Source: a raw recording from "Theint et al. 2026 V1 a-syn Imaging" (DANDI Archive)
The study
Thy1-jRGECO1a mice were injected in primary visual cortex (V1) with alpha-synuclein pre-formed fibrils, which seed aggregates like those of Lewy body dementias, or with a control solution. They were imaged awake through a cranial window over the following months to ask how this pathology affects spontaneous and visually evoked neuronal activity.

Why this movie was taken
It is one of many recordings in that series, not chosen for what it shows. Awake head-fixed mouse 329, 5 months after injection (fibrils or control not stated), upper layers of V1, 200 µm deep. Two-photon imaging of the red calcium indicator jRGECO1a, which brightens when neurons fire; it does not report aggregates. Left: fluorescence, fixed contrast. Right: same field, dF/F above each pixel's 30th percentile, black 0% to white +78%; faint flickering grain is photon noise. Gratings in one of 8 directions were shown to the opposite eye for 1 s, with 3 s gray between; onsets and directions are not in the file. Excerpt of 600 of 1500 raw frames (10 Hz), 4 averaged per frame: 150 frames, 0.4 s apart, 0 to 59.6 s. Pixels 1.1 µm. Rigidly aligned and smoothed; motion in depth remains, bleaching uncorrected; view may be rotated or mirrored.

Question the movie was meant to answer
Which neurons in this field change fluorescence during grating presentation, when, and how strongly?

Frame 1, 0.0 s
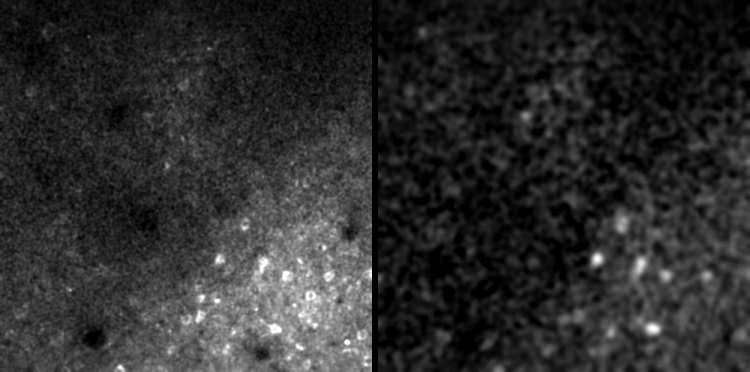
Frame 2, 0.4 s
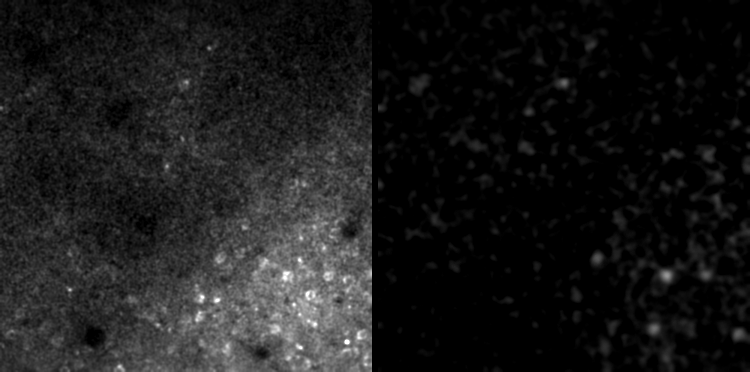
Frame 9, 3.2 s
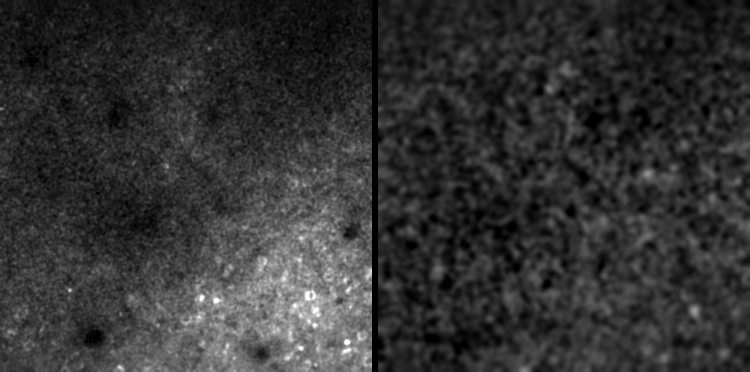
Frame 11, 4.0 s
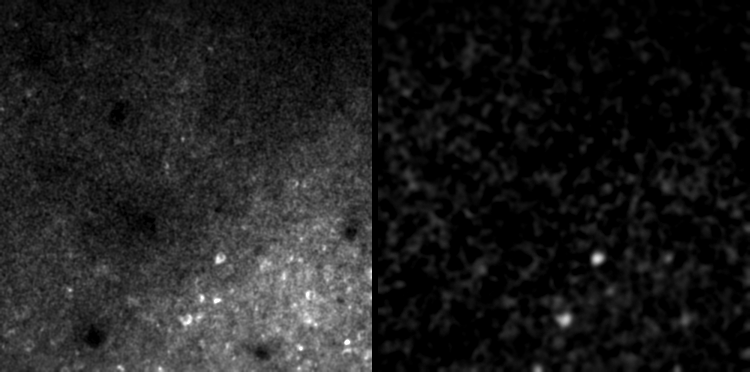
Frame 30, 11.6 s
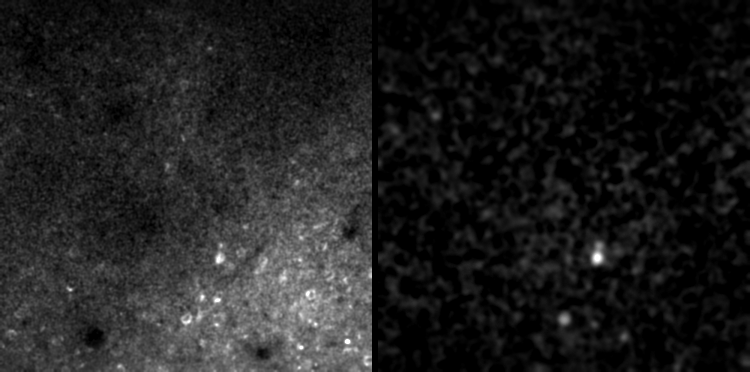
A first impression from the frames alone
Slower 16 s structure on top of the 4 s cycle: some neurons and the larger recruitments return about every fourth cycle. Seen: one deep soma fires near 0, 16, 32 and 48 s, with extra firing near 8 and 60 s. A second soma toward the field edge appears raised at 20.4 s (weakly), 35.6-36.8 s (strongly) and 51.2-52.4 s (weakly), again about 16 s apart, with an extra event at 47.6 s. The larger group events include 0, 16, 32 and 48 s, though 19.6 and 59.6 s are large too. Inference: if the eight directions ran in a fixed 45-degree sequence every 4 s, each orientation would return every four cycles (16 s) and each direction every eight (32 s). Orientation-tuned cells would then show this spacing, and tuning could be partly recovered without the stimulus log. The off-pattern events and few repeats make coincidence possible, and a random order would remove this explanation.

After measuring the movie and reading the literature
Visual neurons repeat every 32 seconds, barely 16
In two other mice the same sets of visual-cortex cells light up again every 32 s, as expected if eight moving-stripe directions were shown in a fixed repeating order, but in this mouse that repeat is weak and the suggested 16 s rhythm rests essentially on one cell.

What could not be tested comes first: there is no stimulus log, the full recordings are unavailable, and each clip holds fewer than two 32 s sequences. The fixed order proposed below is inferred from cell activity.

A neuron tuned to one direction of moving stripes should fire whenever that direction returns. With eight directions every 4 s in a fixed order, that is every 32 s. The first reader saw a 16 s version in mouse 329.

The single-cell events are real. The deep soma fires six times, four of them 16 s apart (0, 15.2-16, 32, 47.2-48 s), the others at 8.4 and 59.6 s. The second soma fits weakly, with a larger off-pattern event at 9.6 s. The rhythm does not generalise: 1 to 3 of 66 somata recur at 16 s at p<0.05, as chance predicts, the population fold is not significant, and mean recurrence at 16 s is below the shuffled average.

At 32 s the main movie has a weak excess (p=0.005; 0.048 after correction for ten lags). Eleven of 66 cells and 5 of 7 cycle pairs support it. It depends on about five cells, and an off-grid 34 s lag is as high. Position decoding fails (1 of 12).

The other animals carry the case. In mouse 408, 24 of 72 cells and 7 of 7 cycle pairs recur at 32 s; in mouse 122, 16 of 54 cells and 6 of 7 pairs, each p<0.0001. Some of the same somata reappear 32 s later in mouse 408. The effect survives removal of the population mean and of the five strongest cells. Two of two spontaneous movies, processed identically, lack it, so averaging or projection is an unlikely source. The third grating movie, same mouse at 36 um, does not show it, but has only 7 usable cells.

Mouse 122 also repeats at 16 s, with positions pairing exactly half a sequence apart. Mouse 408 instead has secondary peaks at 12 and 20 s, and its pairing does not reproduce in split halves. So a half-sequence repeat depends on the session, and reading it as opposite directions is inference.

The reader's mechanism is therefore right in kind for two sessions, and only suggestive in the main movie, where the 16 s evidence is most likely coincidence. No reading about pathology is possible. The paper could not be opened, and the record gives no order. Ordered grating sequences are an established design (PMC8397766). This is ordinary tuning under a periodic stimulus, of use mainly for recovering a missing log.

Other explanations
1. Chance coincidence for the main movie's 16 s claim (about 80-85%). For: no excess of 16 s cells (1-3 of 66), lag 16 below average, off-pattern events in both somata. Against: the deep soma alone repeats four times with clear events.
2. The deep soma is tuned to one orientation whose directions were 16 s apart in this session (about 15%). For: that arrangement fits mouse 122. Against: other cells of the main field show no 16 s pairing; its best position pairing is not reproducible (0.22 of 4 pairs, below chance).
3. Random direction order on each trial. Against: the sharp 32 s repeat in mice 122 and 408 makes it very unlikely there. For the main movie alone, and for the 36 um movie of the same mouse, it is not excluded.
4. Slow internal or arousal rhythm. Against: 32 s absent in 2 of 2 spontaneous movies; the repeat survives removal of the population mean; peaks about one frame wide. Could still contribute to group events in the main movie.
5. Processing artefact (projection, 4-frame averaging, excerpting, drift, display). Averaging puts exactly ten frames in a 4 s cycle, but the spontaneous movies had identical processing and show no 32 s repeat. Shift was at most 1 raw px in the main movie and 8 in mouse 408. The clip's 30th-percentile baseline was not used. Excerpting cannot create the repeat but, with so few repeats, can create a coincidental 16 s pattern: this is the main weakness of the original claim.

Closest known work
PMC8397766 (opened at Methods) is the nearest: mouse V1 two-photon imaging, 12 grating directions presented in order, 2 s on and 4 s gray, 8 repeats. Same: a fixed sequence in which each direction, and so tuned responses, returns with the sequence period. Differs: the order is declared there and is a design feature; here it is inferred from cells. Left as new: only the likely order structure of these unlabelled sessions.
PMC9981605 (not opened, abstract): V1 responses to random versus predictably rotating gratings; a different question.
PMC10849505 (not opened, abstract): sequence learning over days in V1; a different question.
PMC6448874 (not opened, abstract): ordinary V1 orientation tuning with drifting gratings.
PMC8643497 (opened, searched for grating words): alpha-synuclein seeding and cortical two-photon activity; the returned passage concerns whisking and stationary epochs, no grating order.

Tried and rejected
Pixel-pattern analysis in mouse 122 was dominated by 32 pixels with very large swings; replaced by somata. It gave p=0.0067 at 32 s and 0.17 at 16 s in the main movie. A skewness detector showed the 32 s peak in mice 122 and 408 but found no cells in the 36 um movie; the second found 7.
A dense all-pixel test with running-mean detrending was rejected because it also 'finds' 12 s in both spontaneous movies (p=0.005 and 0.014); its values for the main movie (16 s p=0.042, 32 s p=0.044) and the 36 um movie (32 s p=0.026) are therefore not used.
Against the reading: in the main movie, per-cell amplitude scores show no excess at 12, 16, 20 or 32 s (32 s p=0.18, 0.11); position decoding 1/12, p=0.49; mouse 408 decoding 3/12, p=0.10; mouse 122 5/12, p=0.010 (phase window chosen from the 32 s repeat). Mouse 408's 20 s peak alone is p=0.06 and its 12 s peak 0.09 after ten-lag correction. Whole-field brightness in the main movie has no 16 s structure (-0.14).
Sensitivity: 20-cell subsets of mice 122 and 408 detect 32 s in 85-88% of draws.

